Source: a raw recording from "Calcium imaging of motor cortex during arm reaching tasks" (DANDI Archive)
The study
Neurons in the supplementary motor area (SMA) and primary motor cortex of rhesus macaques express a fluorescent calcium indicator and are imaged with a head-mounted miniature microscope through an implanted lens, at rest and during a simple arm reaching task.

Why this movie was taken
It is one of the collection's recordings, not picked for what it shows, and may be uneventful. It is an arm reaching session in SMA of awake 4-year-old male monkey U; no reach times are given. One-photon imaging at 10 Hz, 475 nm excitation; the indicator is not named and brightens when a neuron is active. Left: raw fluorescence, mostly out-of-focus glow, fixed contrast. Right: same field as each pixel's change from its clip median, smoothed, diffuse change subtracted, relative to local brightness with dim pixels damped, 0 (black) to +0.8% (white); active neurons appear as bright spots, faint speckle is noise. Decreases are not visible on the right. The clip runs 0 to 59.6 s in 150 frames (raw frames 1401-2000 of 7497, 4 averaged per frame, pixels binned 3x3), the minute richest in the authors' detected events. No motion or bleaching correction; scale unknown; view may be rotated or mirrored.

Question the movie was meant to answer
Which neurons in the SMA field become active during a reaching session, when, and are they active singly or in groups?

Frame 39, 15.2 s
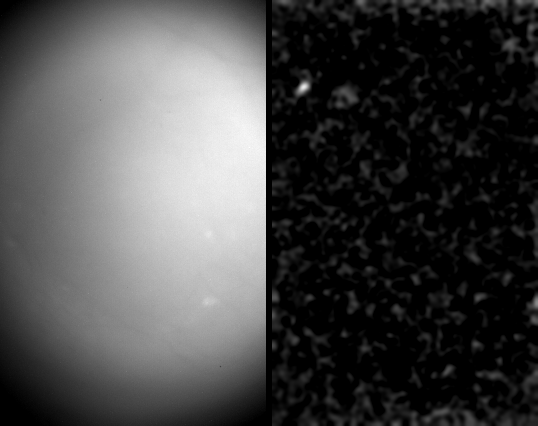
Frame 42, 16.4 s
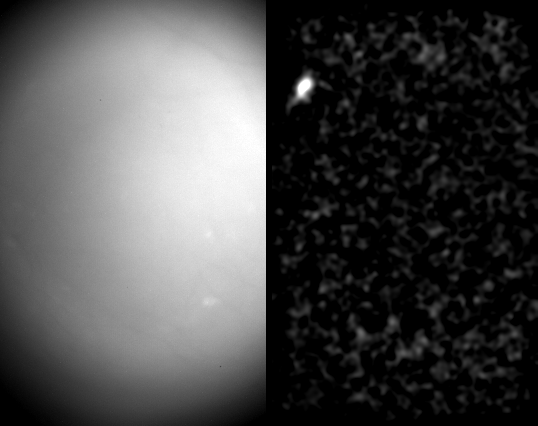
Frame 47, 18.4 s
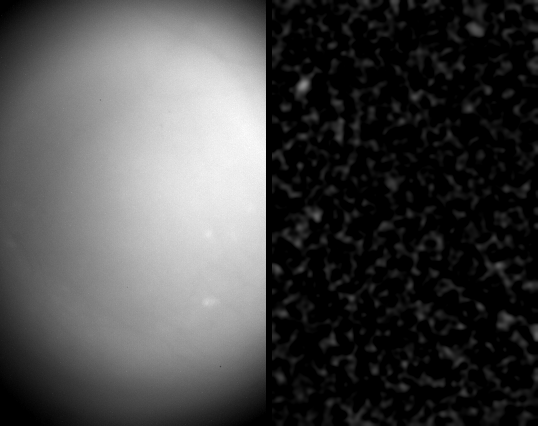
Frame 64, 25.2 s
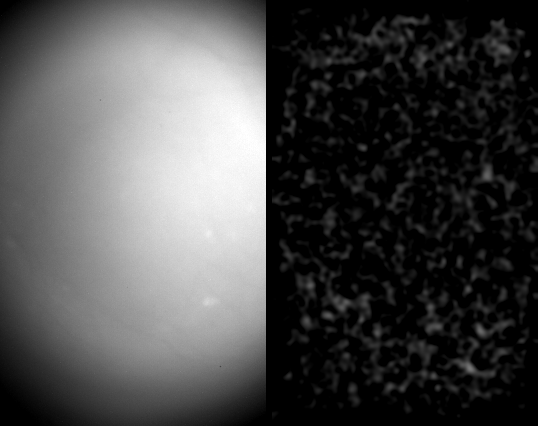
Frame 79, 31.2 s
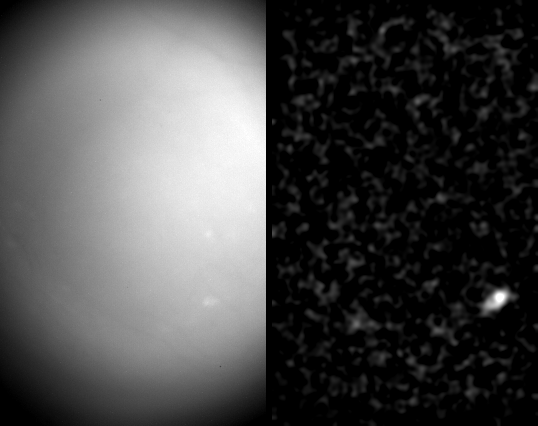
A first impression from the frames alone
The same neuron starts both of its bursts at a low in the field-wide glow, and the glow peaks about 1 to 1.5 s later. Seen: at 15.2 s and again at 35.6 s the margins of the change view are bright, which goes with low glow, just as this neuron comes on. By 16.4-16.8 s and 36.8 s the raw glow is high and the margins go black while the neuron is at its ceiling. The notes linked only the glow peaks to the bursts; the repeated order of dip, soma onset and glow rise is an addition. Other sources also start at low glow (43.2 s and 56.0 s), but a high glow does not always follow within the same time. Inference: a recurring behavioural or arousal event could first recruit this cell and then widespread neuropil, or motion or blood flow around a reach could produce the glow cycle. There are only two repeats, and both the glow and the lag were judged by eye.

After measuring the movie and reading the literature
One neuron's two bursts match big brightness swings
In one minute of recording from a monkey's movement-planning cortex, one brain cell burst twice, each time starting near a dip in the overall glow and peaking just before the glow did, but four of seven large glow swings passed without this cell, so two matches cannot show that the events are linked.

The tests that would decide this claim, the full 7497-frame session with reach times and a blood-volume control, cannot be run here. In the available minute, one cell gives two bursts.

Those bursts are real. A spot at y85, x30 of the raw panel rises above its surround from about 14.4 s and 35.6 s. Removing distant glow leaves peaks of 13 and 11 noise SD; dividing by a local ring leaves 12 and 9. Lateral shift stays within 0.1 binned pixel with a recovered control.

The order seen by eye is partly right. Glow bottoms at 15.2 and 35.6 s and peaks at 16.8 and 36.8 s, and the soma peaks one bin earlier each time, a lead of 0.3-0.5 s that 0.4 s averaging barely resolves. The sequences differ: in the first the cell starts 0.4-0.8 s before the trough and 2.0-2.4 s before the glow peak; in the second it starts at the trough and 1.2 s before the peak at most thresholds. Bright margins are a sound proxy for low glow.

The link is unproven. Only two of seven large swings carry a burst, one a single weak frame, four nothing. Those two are the largest of the seven, and the rises have post hoc p of about 0.01 for most onset choices but 0.11 for one. Being near a trough twice has 6-16% chance. Cross-correlation is null, but a synthetic cell tied only to the two or three largest swings was missed too, so this excludes only consistent coupling. Among nine clusters of other onsets, one precedes a large rise (p 0.33). The clip was chosen as the richest minute, which favours coincident events. A loose common driver is my leading reading at even odds, with coincidence close behind.

What the glow is remains untested. It is one spatial mode. Two static bodies scale with it at about half the rate expected from lamp gain, while vessels and dust are compatible with full scaling; the unknown black level, dimmer bodies that were uninformative and possible activity of the bodies weaken this. Neuropil, deeper cells, axial motion, breathing and blood volume all remain possible.

The source paper filters the glow out and reports task modulation, co-activation and sequences of cells. Fast background swings are standard in such recordings (PMC5871355). The nearest opened paper, PMC5328594, already shows a cortical dip then rise around one neuron's spikes in mice. What is left as new is the macaque SMA setting, with two uncontrolled examples.

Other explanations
1) Coincidence (39%): troughs are frequent (24% of frames within 0.4 s), most swings lack the cell. Against: two of two bursts on the two largest swings.
2) Background bleed-through (<2%): excluded by regression, division, and silent swings.
3) Lateral motion (<3%): registration range within 0.1 binned px, 1 px control recovered. Dust could anchor registration; body centroids show no burst-locked jump but are noisy (SD up to 0.16 px), one correlating with glow at r -0.36. Axial motion is not excluded as a source of glow.
4) Haemodynamics or respiration as glow: not excluded. One mode holds 98.6% of variance; early peaks 3.6-4.4 s apart. No reference channel.
5) Lamp or camera gain alone: disfavoured. Contrast of two static bodies scales with glow at 0.42-0.61 and 0.40-0.56 (intervals below 1), vessels at 0.84-1.31, dust at 0.72-1.05. Caveats: the true black level is unknown and moves these slopes (texture 0.83-1.28), the bodies could change activity, and four dimmer bodies gave uninformative slopes (-1.8 to -0.1).
6) Trial locking: hold and reach trials of several seconds could cycle the glow; untestable without reach times.
7) Processing: the excerpt is the minute richest in detected events, which favours bursts coinciding with population events by selection; 4-frame averaging cannot resolve the 0.3-0.5 s peak lead. The right panel's margins and black borders are made by its background subtraction. The raw-panel burst and glow traces do not depend on that panel.

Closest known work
Nearest: PMC5328594 (opened in passages), spike-triggered wide-field GCaMP maps in mice; one thalamic neuron had a transient pre-spike cortical depression followed by activation at spike time. Same: one cell against field-wide calcium signal, dip then rise. Differs: mouse, electrode spikes averaged over many events, haemodynamic check. Left as new here: only the setting (macaque SMA, one-photon endoscope) and two uncontrolled examples.
PMC5871355 (opened in passages): one-photon endoscope background fluctuates on neuronal timescales, from out-of-focus neuropil, blood and z drift. Same glow; no cell-order claim.
PMC13171287 (opened in passages): macaque V1/V4 population coupling and ON-OFF transitions; electrodes, visual areas.
PMC6450901 (opened in passages): rat motor cortex, weakly versus strongly population-coupled neurons; electrodes.
PMC8382832 (opened in passages): macaque V1 microendoscope with CNMF-E; no global-glow analysis in passages seen.
PMC8211867, PMC9186107: search results only, not opened.

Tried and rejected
Bleed-through into soma (rejected); lateral motion (rejected with the caveats given); duplicated frames (none: minimum inter-frame change 1.49 grey levels) and saturation (at most about 0.1% of pixels in sampled frames); uniform lamp gain (disfavoured). Sharpness versus glow (r -0.84) not used: its size matches falling shot noise. Other sources tested for the same pattern: 9 onset clusters, 1 of 9 followed by a rise >=3.3%, mean rise 1.75, circular p 0.33; so no general rule that cells start before glow rises, and no formal cell-specificity test is possible with two bursts. Those detections include unvetted ones, some near the field edge. Whole-clip cross-correlation null but underpowered.

